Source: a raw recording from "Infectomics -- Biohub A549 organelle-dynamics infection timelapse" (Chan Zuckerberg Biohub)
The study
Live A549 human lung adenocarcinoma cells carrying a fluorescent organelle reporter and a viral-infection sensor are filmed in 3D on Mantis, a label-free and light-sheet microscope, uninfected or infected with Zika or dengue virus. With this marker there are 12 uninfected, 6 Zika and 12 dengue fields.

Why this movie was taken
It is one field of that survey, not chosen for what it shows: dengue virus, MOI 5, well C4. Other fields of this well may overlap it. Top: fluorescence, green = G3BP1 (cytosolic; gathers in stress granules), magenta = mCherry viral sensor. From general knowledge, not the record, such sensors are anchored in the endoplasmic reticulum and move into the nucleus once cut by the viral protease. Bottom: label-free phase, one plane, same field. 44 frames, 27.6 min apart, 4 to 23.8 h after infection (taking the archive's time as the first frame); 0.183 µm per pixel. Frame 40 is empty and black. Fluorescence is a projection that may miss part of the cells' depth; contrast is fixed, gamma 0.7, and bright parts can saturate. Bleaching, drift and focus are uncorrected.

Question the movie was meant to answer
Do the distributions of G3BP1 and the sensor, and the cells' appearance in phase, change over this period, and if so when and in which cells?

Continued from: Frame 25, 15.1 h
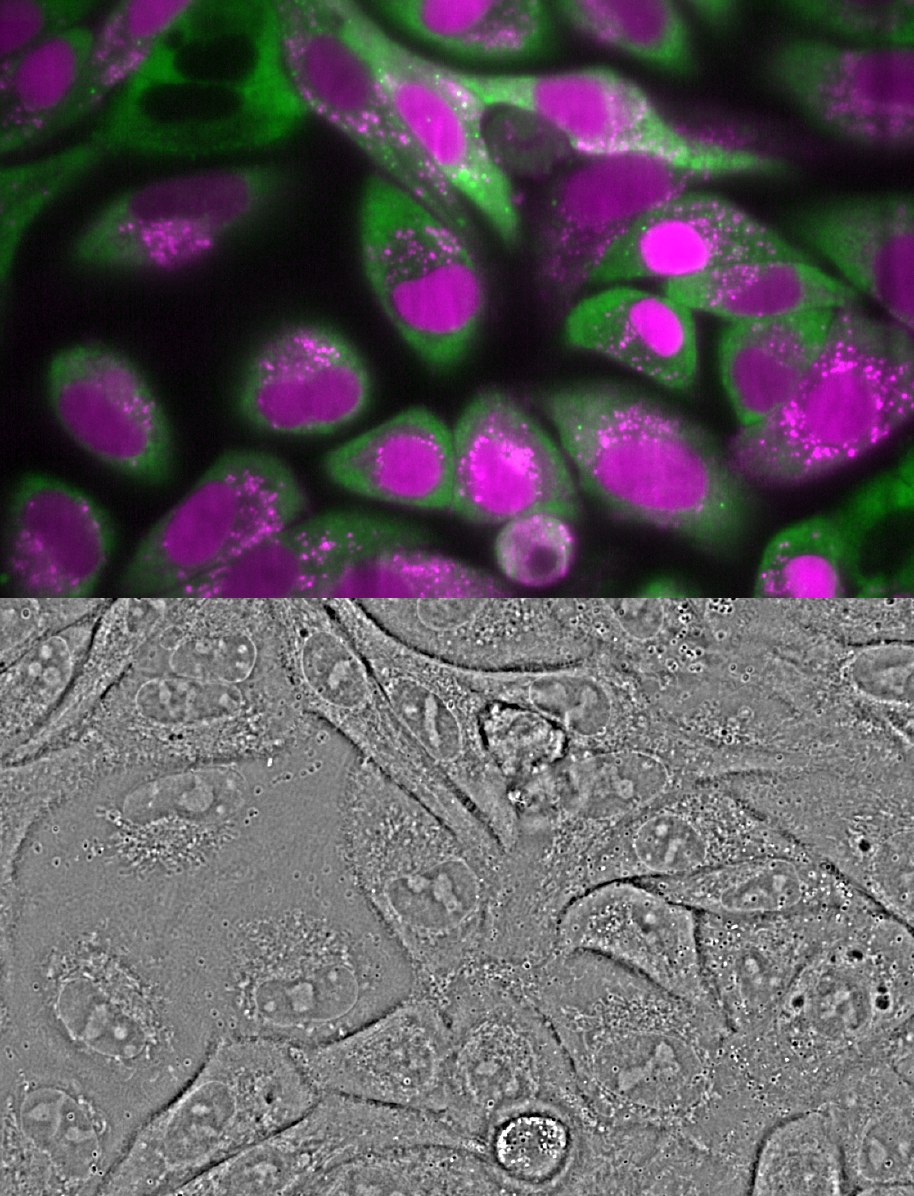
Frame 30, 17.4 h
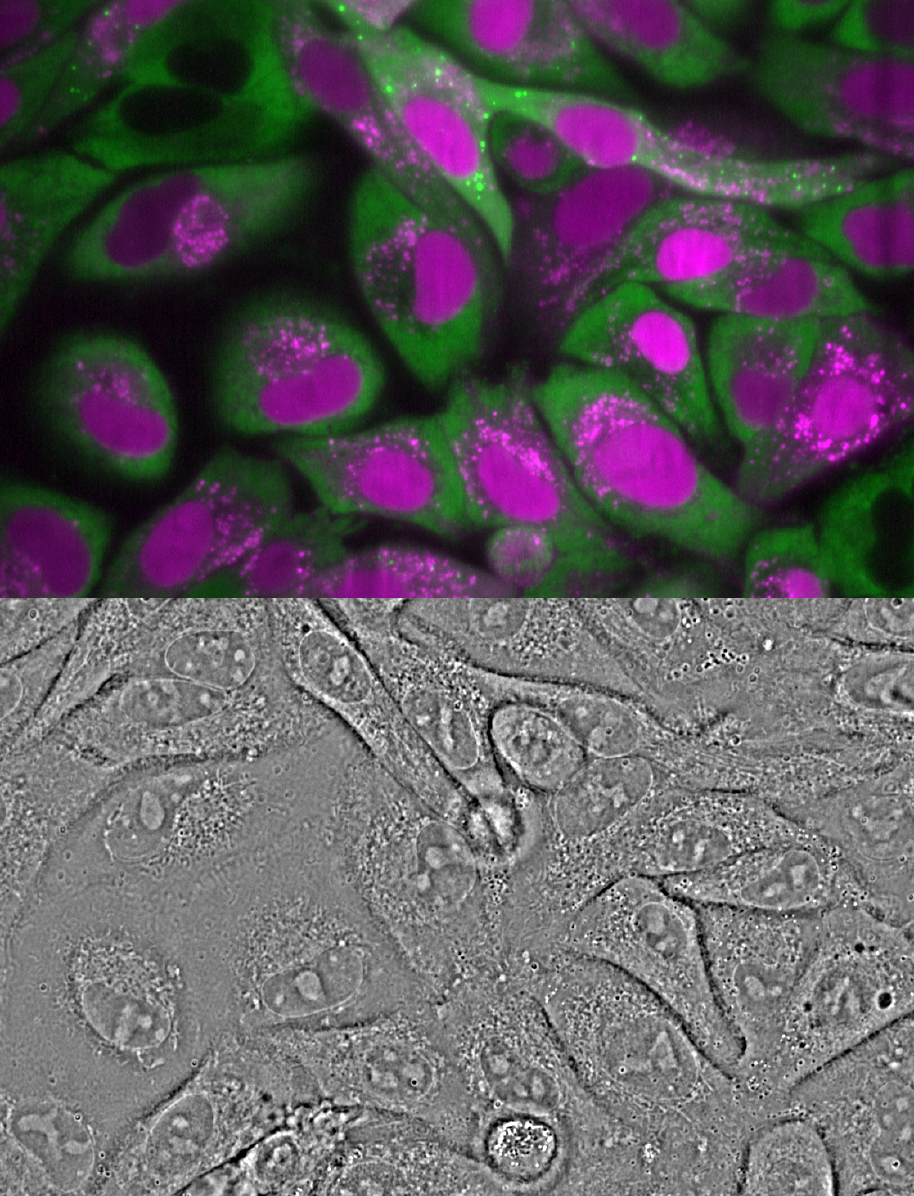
A lasting stress response now holds in the G3BP1-rich spindle cell, whose nucleus already holds raised sensor. The foci that appeared in its tail at 14.1 h sharpen by 15.5 h, and fewer, larger ones remain at 17.4 h, suggesting fusion and a stall in translation lasting more than three hours, longer than earlier episodes. Smaller foci also dot a cell near the opposite edge. If the nuclear signal reports protease, dengue is not preventing granules here, although in other cell lines it represses them (PMC5225315); high G3BP1 expression could itself favour condensation.

Nuclear sensor stays raised in many undivided cells while cytoplasmic G3BP1 margins reappear, so optical depth alone is unlikely to explain it. The two bright daughters' nuclei dim slightly at 16.4 h, but so do most other raised nuclei in the same frame, so this is probably a shared shift in imaging depth rather than loss of sensor.

The small cell that contracted beside the elongated cells has a sensor-tinted nucleus and a G3BP1 rim again from 15.5 h, so it survived, though it stays smaller. A division with its second daughter unseen, or recovery after injury, would both fit. At the lower edge, another cell develops a rough, bleb-like margin, possibly contracting.

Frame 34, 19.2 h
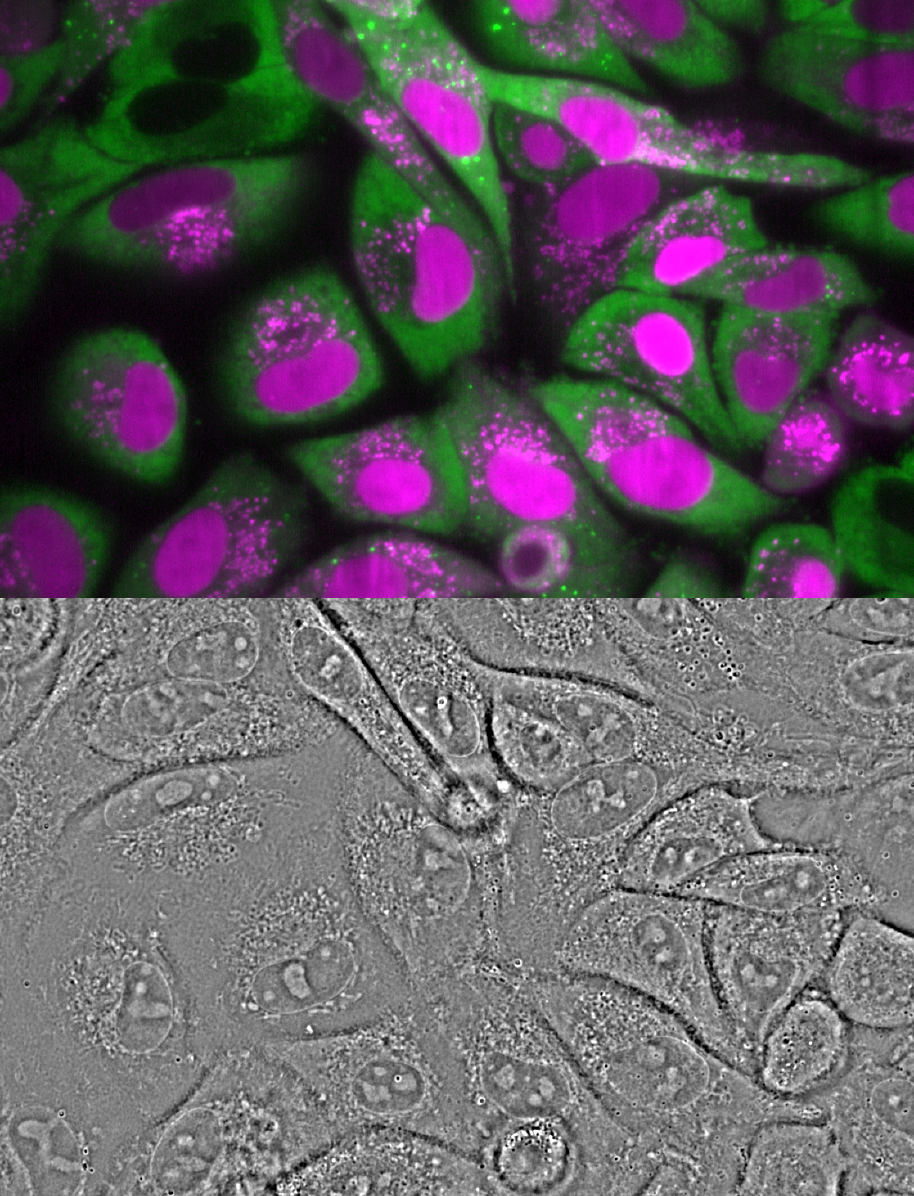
The puncta-ringed cell divides, exposing a soluble sensor pool. Its nucleus is bright at 17.8 h; by 18.3 h, as the cell retracts, that signal is diffuse throughout the cell while puncta remain discrete. This fits envelope breakdown releasing soluble nuclear mCherry. It rounds by 18.7 h and is two bodies by 19.2 h, so infection, if present, has not blocked mitosis.

Nuclear sensor rises further in several undivided cells, including the large cells below the bright daughters, the tall central cell and the cell with the indented nucleus, consistent with continuing cleavage. The daughters' nuclei are bright again, so their earlier dimming was not a lasting decline. The sensor-negative pair stays uninformative.

Stress granules differ in duration between cells. The spindle cell keeps many discrete foci at 18.7 and 19.2 h, now more around and above its nucleus than in its tail; they only seem to fade at 18.3 h, when thin margins everywhere dim with a depth shift. Its translation has therefore probably been restrained for about five hours. A flat cell beside the upper bright daughter forms small foci at 17.8 h that are largely gone by 19.2 h, while foci appear in a cell at the upper edge.

The blebbing lower-edge cell has lost its nuclear sensor and G3BP1 by 17.8 h, leaving granular material, probably death, cause unknown.

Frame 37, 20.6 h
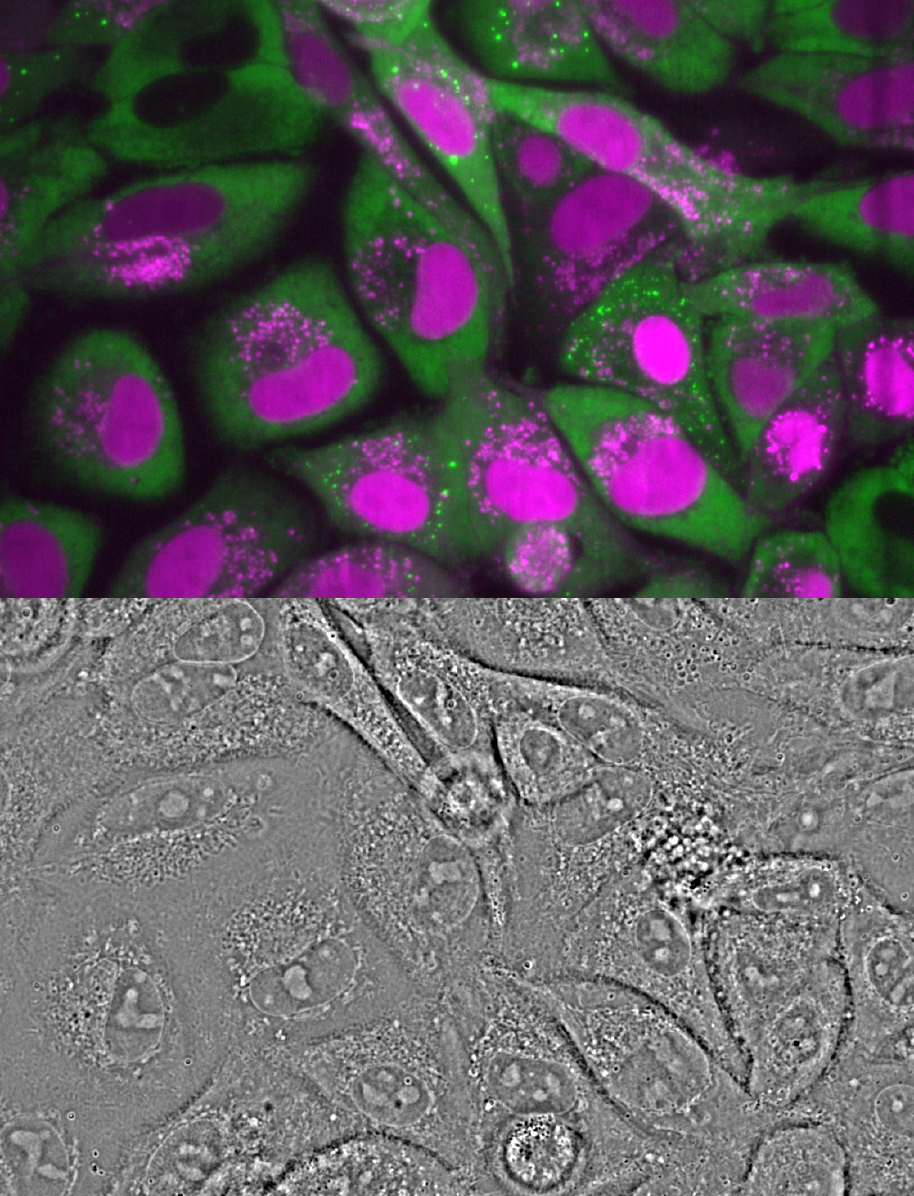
The brightest nuclear-sensor lineage now splits in fate: one sister dies while the other mounts a stress response. The upper bright daughter contracts and blebs at 19.7 h, its smaller nucleus still full of sensor. By 20.1 h it has lost that nuclear pool and its diffuse G3BP1, leaving granular debris and sensor puncta. This suggests membrane rupture soon after blebbing, as in apoptosis with secondary lysis, though other lytic death is possible. High nuclear sensor may mark advanced infection, but one death does not establish a link.

Its sister keeps G3BP1 diffuse through 20.1 h, then condenses it into many small foci by 20.6 h. An internal response to viral RNA would fit; stress from the lysed neighbour is possible. Foci also grow more distinct in the upper-edge cell and appear in a lower cell with a bright nucleus.

The puncta-ringed cell's daughters respread, and their nuclei refill with sensor, supporting re-import. Other raised nuclei show little further increase.

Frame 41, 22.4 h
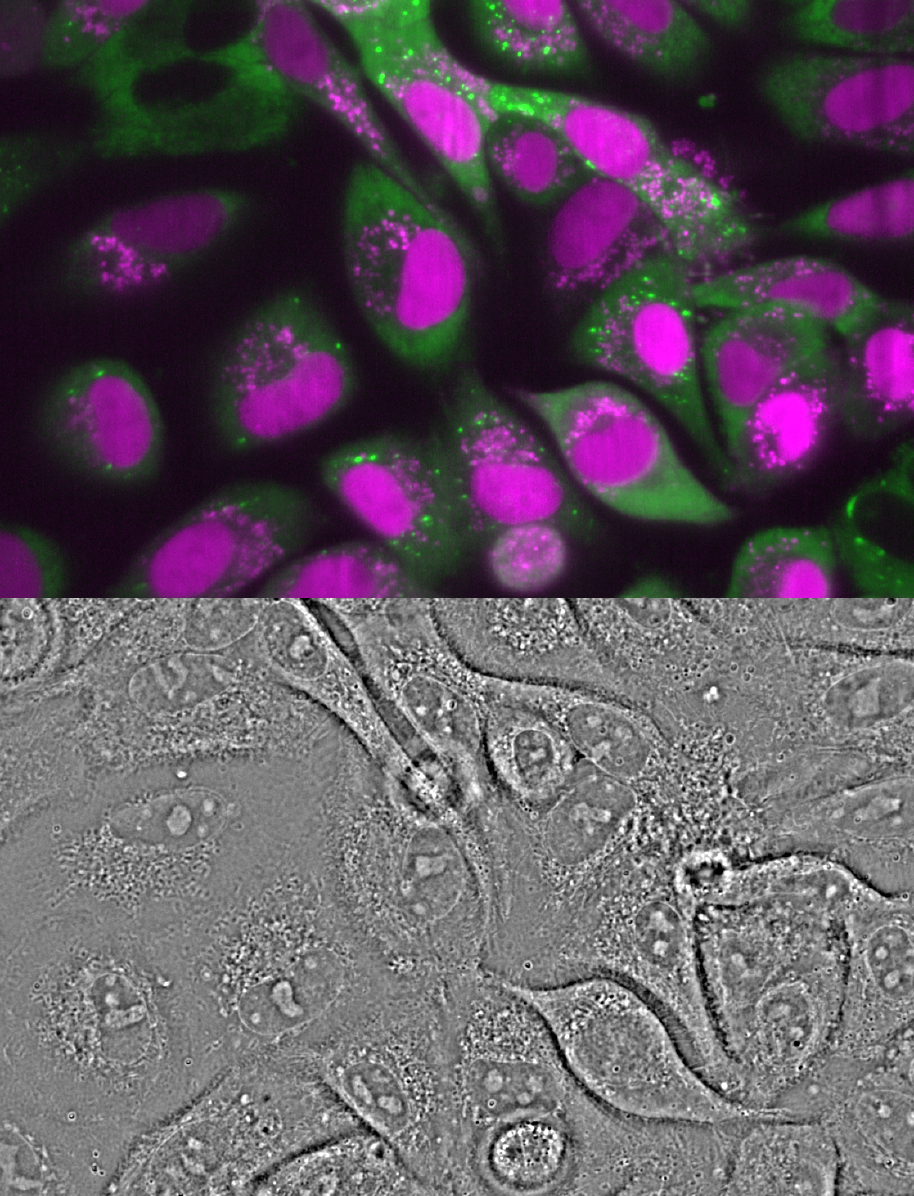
The stress response is now spreading through the population. The cell with the indented nucleus and its flatter neighbour, both smooth at 20.6 h, condense G3BP1 into scattered foci by 21.5 h. Foci persist in the surviving bright sister, apparently fewer and coarser by 22.4 h, and become prominent in the elongated cells, suggesting translation stays stalled for longer than in the brief early episodes. Advancing infection could drive this, but near-synchronous onset also allows a shared stress. The tall central cell has a bright nucleus yet stays smooth, so raised nuclear sensor does not by itself predict granules. A cell at the lower edge also forms foci by 21.5 h, merging into a large perinuclear patch by 22.4 h. It has shown no sensor in cytoplasm or nucleus since 4 h, so its dark nucleus says nothing about protease, but it shows that granules do not depend on sensor expression.

The large cell beside the sister contracts into a smooth spindle by 22.4 h. Its nuclear outline and nucleoli fade in phase, while sensor dims in the nucleus and spreads into the cytoplasm, probably nuclear envelope breakdown at mitotic entry, though prelytic leakage is possible.

Elsewhere, cytoplasmic margins vanish in fluorescence while phase shows cells still spread, suggesting a depth shift rather than G3BP1 loss.

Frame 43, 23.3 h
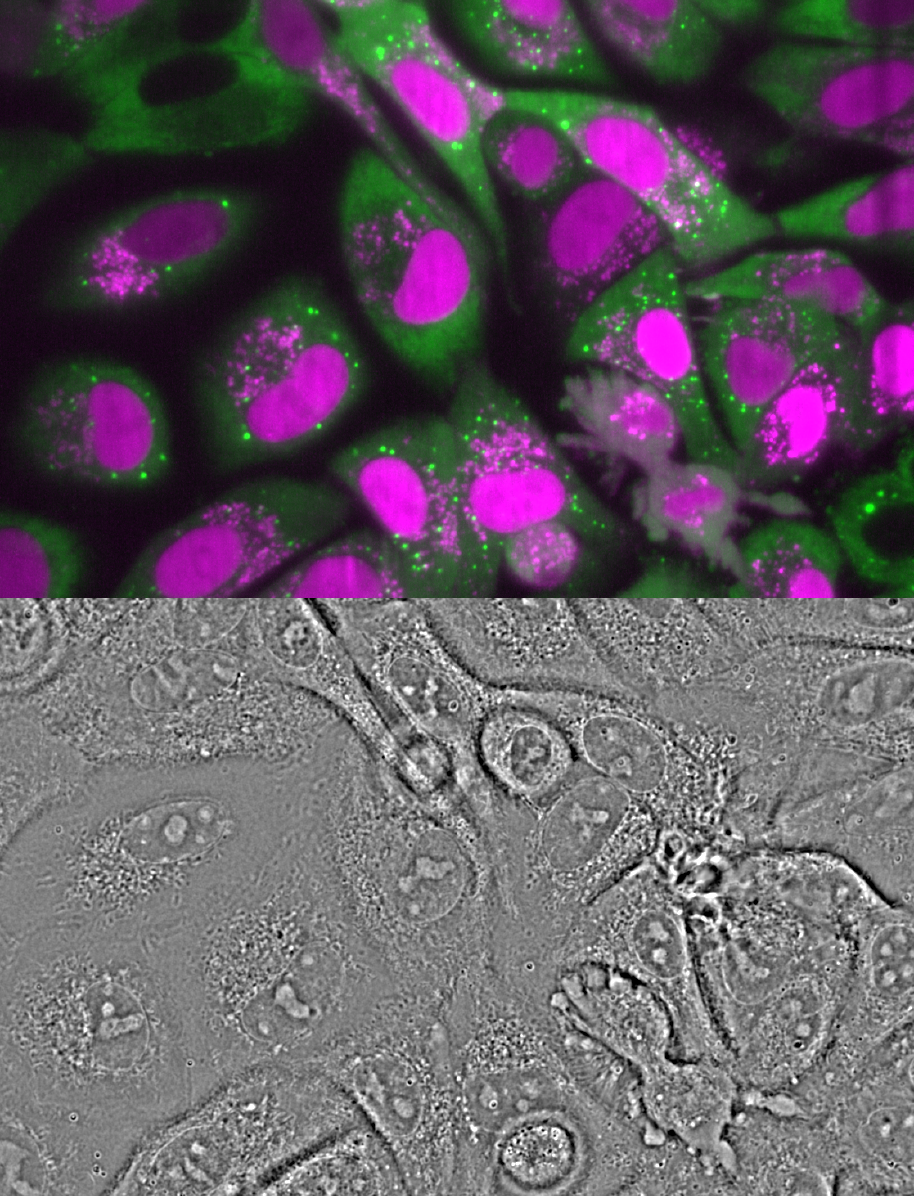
The large cell beside the surviving bright sister completes mitosis. By 22.9 h it is a smooth sphere on retraction fibres, with G3BP1 and soluble sensor mixed around a dim central band, probably aligned chromosomes. By 23.3 h two daughters are respreading with ruffled, finger-like margins, and sensor already concentrates in their small nuclei, again consistent with rapid re-import. Their G3BP1 shows no foci.

The stress response persists and reaches more cells. Discrete round foci dot the indented-nucleus cell and its neighbour, the lower pair and the surviving sister, while patchy G3BP1 in the elongated cells resolves into rounder granules, as expected of liquid-like condensates. The cell that made the first granules, smooth at 22.9 h, forms a few again at 23.3 h although its nuclear sensor is still as low as in uninfected cells. Returning cytoplasmic margins support the earlier depth-shift reading, which may also exaggerate the apparent gain in foci. The tall central cell, despite its bright nucleus, and the sensor-negative pair stay largely smooth, so any shared stress does not act equally. Nuclear sensor is somewhat higher again in several undivided cells, though recovery from the depth shift may account for part of this.

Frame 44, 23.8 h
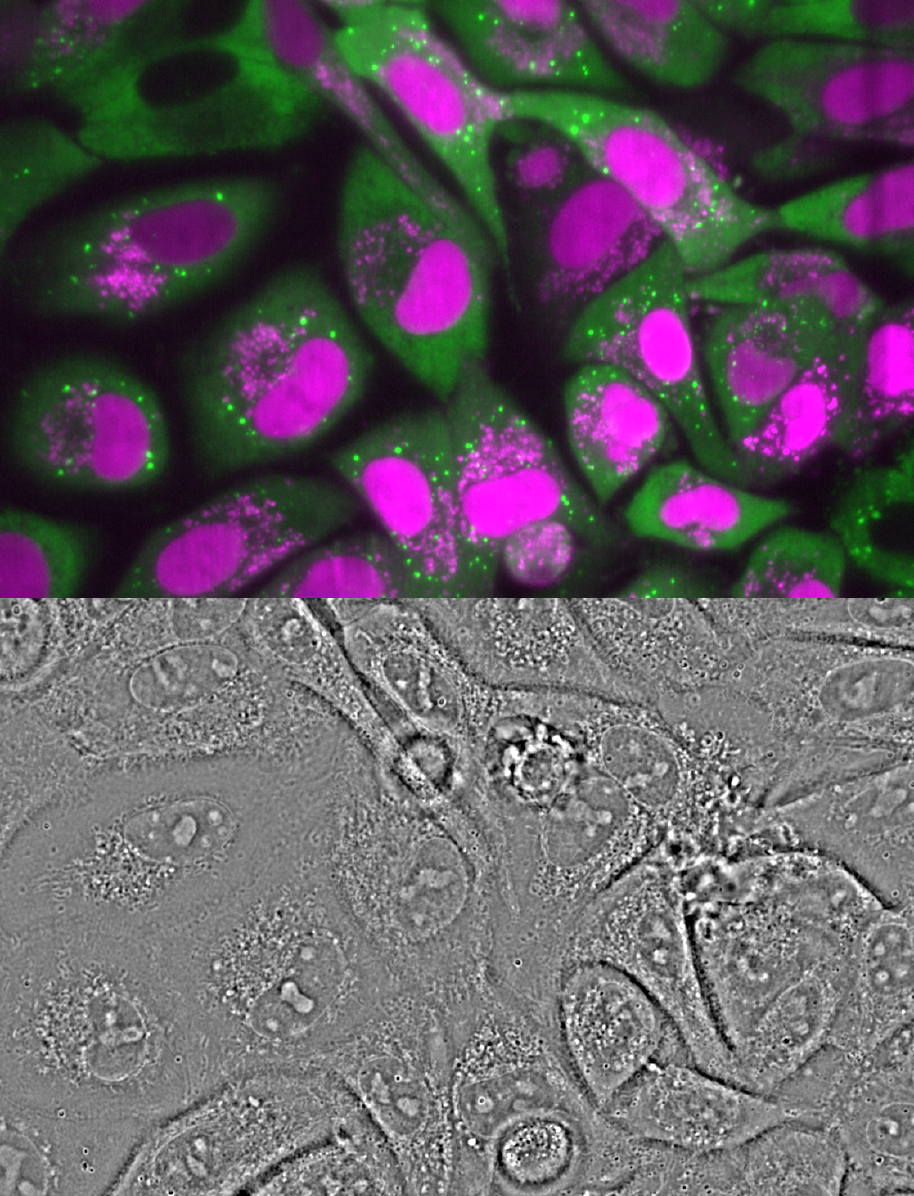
The new daughters rebuild import-competent nuclei within one frame interval. Their ruffled margins smooth as they respread, their nuclei enlarge and fill strongly with sensor, and their cytoplasm changes from mixed signal to mainly G3BP1. This clearly supports re-import of mCherry already soluble before division, so their sudden brightness need not mean new cleavage. The upper daughter now has a few small G3BP1 foci while its sister stays smooth, so stress may return soon after mitosis.

The small rounded cell above the dimmer large nucleus breaks into blebs in phase as its nuclear sensor area shrinks, probably apoptosis, though the movie ends before lysis.

Elsewhere foci persist, while the tall central cell and sensor-negative pair stay largely smooth. Overall, nuclear sensor rises unevenly, from about 9 to 10 h in the first cell and 12 to 15 h in most others, consistent with protease activity. G3BP1 granules shift from mostly brief episodes to a widespread late response. Two uninfected fields of this survey, from one well, show neither change by 23.8 h, although their cells carry the same puncta and divide. Both changes therefore go with dengue exposure; which cells are infected, and whether granules follow viral RNA, remain unproven.

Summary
These A549 cells reveal two linked processes: where the mCherry sensor resides, and whether G3BP1 stays dispersed or condenses into stress-granule-like foci. At 4 h the sensor is a perinuclear haze with puncta, nuclei are dim, and G3BP1 is smooth. One cell forms foci at 6.3–6.8 h and disperses them by 9.1 h, as expected if translation stalls briefly and restarts.

Nuclear sensor begins to rise at about 9–10 h in one large undivided cell, reaching 2.5 times its earlier level by 10.4 h. Others follow unevenly from 10–15 h, and the rise is widespread by 15–20 h. Protease cleavage followed by nuclear entry would explain this. Cells still divide. Mitotic cells mix soluble sensor with cytoplasm, and daughters quickly reconcentrate it in their nuclei.

G3BP1 foci come and go in several cells at 13–19 h but persist in the spindle cell from 14.1 h. They spread to many cells from 20.6 h and persist to 23.8 h, suggesting more sustained stress. A lower-edge cell breaks down by 17.8 h, one bright daughter blebs and lyses at 19.7–20.1 h, and another cell blebs at the end.

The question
Yes, both distributions clearly change. Nuclear sensor is near baseline in most cells at 9.1 h, raised in many at 15.1 h and high in most at 20.6–23.8 h; the sensor-negative cells cannot report. G3BP1 is diffuse at 9.1 h and in most cells at 15.1 h, and forms foci in many cells at 23.8 h. Phase shows divisions throughout and a few deaths, but most cells remain spread with intact nuclei and nucleoli. Depth shifts affect cytoplasmic brightness and focus counts. Two uninfected fields, both from one well, show no nuclear rise and few or no foci by 23.8 h, so both changes go with dengue exposure. A dengue reporter of the same general design elsewhere starts moving at about 8 h and is half-maximal at about 14 h, with no rise in uninfected cells (PMC9640912), close to the timing here. Without infection staining, individual cells cannot be called infected, nor protease onset timed exactly. An occasional cell also dies in the uninfected fields, so the deaths cannot be assigned to virus.

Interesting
First, division makes soluble sensor conspicuous: daughters' small nuclei brighten at 11.8 h and 23.3–23.8 h. I am fairly confident in re-import. Viral cleavage probably freed the pool, because the first mother's nucleus was already brightening before mitosis and daughters in an uninfected field stay dim. Test a non-cleavable sensor and an NS2B-NS3 inhibitor.

Second, granules and nuclear sensor are loosely coupled. The tall central cell's nuclear sensor rises about sevenfold yet it stays smooth, whereas the cell that made the first granules forms them again at 23.3 h with nuclear sensor still in the uninfected range. The lower-edge cell that forms foci lacks sensor altogether and cannot count as a mismatch. Widespread granules are also unexpected, since dengue represses stress granules and eIF2α phosphorylation in other work (PMC5225315). Reporter G3BP1 level may set the threshold, or cells may differ in RNA sensing or viral suppression. The mismatch rests on few cells and its cause is uncertain. Stain for viral double-stranded RNA, NS3 and phosphorylated eIF2α, and test PKR loss.

Third, the refractile droplets that crowd several cells at 4 h are already sparse by 15 h and remain so, while finer granular material gathers beside several nuclei. Dense droplet clusters remain at 15 h in an uninfected field, though they too look thinner by 23.8 h. Lipid droplet consumption is possible, as reported for dengue (PMC3185800), as is organelle remodelling. Confidence is low because phase samples one plane. Use lipid and ER markers in volumetric imaging.

